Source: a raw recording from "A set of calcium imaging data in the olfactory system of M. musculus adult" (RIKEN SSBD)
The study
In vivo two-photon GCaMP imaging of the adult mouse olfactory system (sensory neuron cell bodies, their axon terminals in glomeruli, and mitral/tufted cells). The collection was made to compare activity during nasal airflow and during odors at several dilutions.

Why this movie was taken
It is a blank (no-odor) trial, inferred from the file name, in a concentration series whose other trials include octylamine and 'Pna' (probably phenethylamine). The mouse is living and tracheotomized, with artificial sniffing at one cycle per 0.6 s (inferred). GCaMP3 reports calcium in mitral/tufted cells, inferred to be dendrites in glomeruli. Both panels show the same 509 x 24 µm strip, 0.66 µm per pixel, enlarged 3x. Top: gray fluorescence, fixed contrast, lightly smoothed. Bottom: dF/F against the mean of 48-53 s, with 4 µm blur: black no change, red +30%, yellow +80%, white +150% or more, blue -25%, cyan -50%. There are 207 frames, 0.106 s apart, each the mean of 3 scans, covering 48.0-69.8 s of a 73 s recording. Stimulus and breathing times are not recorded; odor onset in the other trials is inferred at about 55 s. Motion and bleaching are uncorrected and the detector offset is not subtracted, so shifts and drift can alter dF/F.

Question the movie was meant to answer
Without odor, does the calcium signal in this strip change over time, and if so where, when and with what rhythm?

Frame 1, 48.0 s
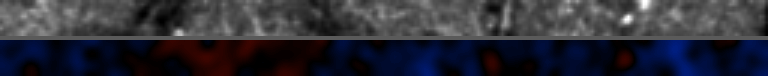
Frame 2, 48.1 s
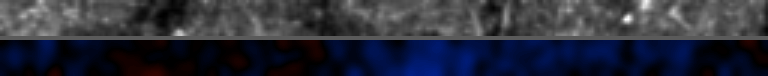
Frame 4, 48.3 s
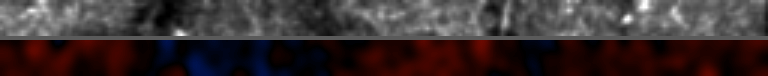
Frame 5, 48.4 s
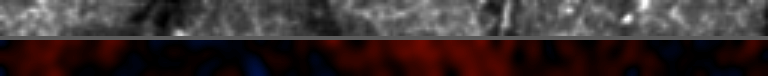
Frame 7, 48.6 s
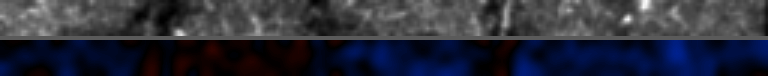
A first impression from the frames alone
One glomerular territory keeps a fixed lag of about a third of a sniff. Seen: the 110 µm stretch is high when its neighbours on both sides are low (48.0, 48.6, 62.9, 66.6 s) and low when they are high (52.6 s). The notes measure a lag of about 0.2 s in every part of the record, unchanged by the mid-strip suppression. Both ends of the strip lead it, so a simple travelling wave along the strip does not fit. Inference: a receptor-specific input delay, or delayed firing set by local inhibition, possibly reflecting different mitral and tufted content.

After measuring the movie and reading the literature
One smell-map unit pulses late every sniff
With no odor present, one roughly 90-micrometre patch of a mouse's smell center brightened about 0.16 to 0.24 seconds after its neighbors in all 36 artificial sniffs of the trial; the lag recurred before odor in four other trials of the same patch, but one odor shortened it, so it is a resting rhythm rather than a fixed delay.

The tests that would settle the cause could not be run: there is no z-stack, inhalation or breathing trace, sensory-axon recording or inhibition block for this strip. What follows concerns one territory in one mouse.

Each patch of the olfactory bulb surface, a glomerulus, collects axons of one receptor type and passes the signal to mitral and tufted cells. In this blank trial the inferred dendritic calcium pulses once per 0.598-s artificial sniff. The territory between two dark gaps pulses late, behind each of the four other territories, in 36 of 36 cycles. The lag is 160-238 ms in every later part of the record and 165-234 ms at the start. Its phase is uniform to 8 ms across the territory and changes by 140 ms in about 10 µm at the right gap. Both ends of the strip lead it, so no wave runs along it.

Averaging and display did not create this: planted lags came through the simulated pipeline unchanged. Lateral movement at the sniff rhythm is below 0.2 µm. Axial movement remains unmeasured, but one rigid movement would give a single time course of either sign, whereas 18% of the phase-map power lies in a second component, and the modulation follows brightness more than gradients.

The lag recurs before odor in 4 of 4 other trials, in 11 of 11 cycles each. The odor periods correct the word 'fixed'. With Pna the territory moves earlier than any pre-odor cycle in 9 of 9 cycles at both dilutions, by a median of 90 and 67 ms. Octylamine is mixed: 5 of 9 cycles earlier at 1:2700, none at 1:900, where it moves 33 ms later. Some neighbors change too: T4's order reverses after octylamine 1:900 and Pna 1:100, and T1 drifts later by about 30 ms. T3 nearly loses its rhythm in those same two trials while T2 continues, so T3 alone does not time T2.

The best reading is glomerulus-specific timing of airflow-driven output. Slower sensory input and inhibition-delayed mitral firing are nearly equal candidates. The advance with Pna leans to inhibition, but an added odor component would look alike, and a long lead cannot be told from a short lag.

The likely source, Iwata et al. 2017, has phase coding in its title but could not be read. The nearest opened paper, PMC7378796, already reports differing mitral and tufted sniff phases without odor, and PMC6597857 glomerulus-specific input latencies. What remains new is small: a sharp step between adjacent territories. It is a real example of a known kind.

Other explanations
1. Axial motion at the sniff or breathing rhythm (about 6%). For: no z control; a sniff-locked optical component mixed with a neural one would also give rank above 1. Against: see rank, brightness-versus-gradient and odor-dependence results.
2. Receptor-specific sensory input delay (about 0.40). For: glomerulus-specific input latencies are established (PMC6597857). Against: must also explain the odor-specific shift.
3. Inhalation-linked suppression of T2 (within the inhibition class). For: seen with clean air in some tufted cells. Against: not exactly antiphase. T2 keeps its rhythm and roughly its phase while T3 is nearly flat, so T3 is not the sole pacemaker.
4. A lead of about 0.36-0.44 s instead of a lag: cannot be excluded without an inhalation trace.
5. Wave along the strip (under 2%): both ends are earlier and the phase is stepwise.
6. Averaging, excerpting or display (under 1%): simulated pipeline returns planted lags exactly.

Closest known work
Nearest opened: PMC7378796: baseline sniff-locked calcium in OSN terminals, mitral and tufted cells, with diverging mitral and tufted phases. Same: no-odor phase differences. Differs: no tracheotomy with imposed sniffs described in the passages read, GCaMP6f, population distributions of somata for output cells. Left as new: only the sharp step between adjacent territories in one strip, and its odor-dependent shift.
PMC6597857 (opened): artificial inhalation; glomerulus-specific OSN latencies, wider MTC diversity; few clean-air responses; odor focus.
PMC7073388 (opened): respiration-locked fluctuations without odor in M/T glomeruli; difference is in amplitude, and no counterphase activity between the homologous pairs.
PMC13116878 (opened): basal glomerular activity map; summarises Iwata et al. as finding airflow responses in about half of glomeruli in axons and 80% in mitral dendrites.
PMC5890244 (abstract only): sister M/T cells respond with diverse timing to odors.
Iwata et al. 2017: not opened.

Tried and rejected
Phase-correlation registration failed on a library argument, replaced by gradient registration with a planted shift. Rejected: travelling wave, whole-field brightness, simple antiphase, averaging or display artefact, and a lag fixed under odor. My first wording that octylamine hardly shifts T2 was too strong and is narrowed. T3 phases below about 0.02 amplitude are not interpretable. Unbinned scans are not available.

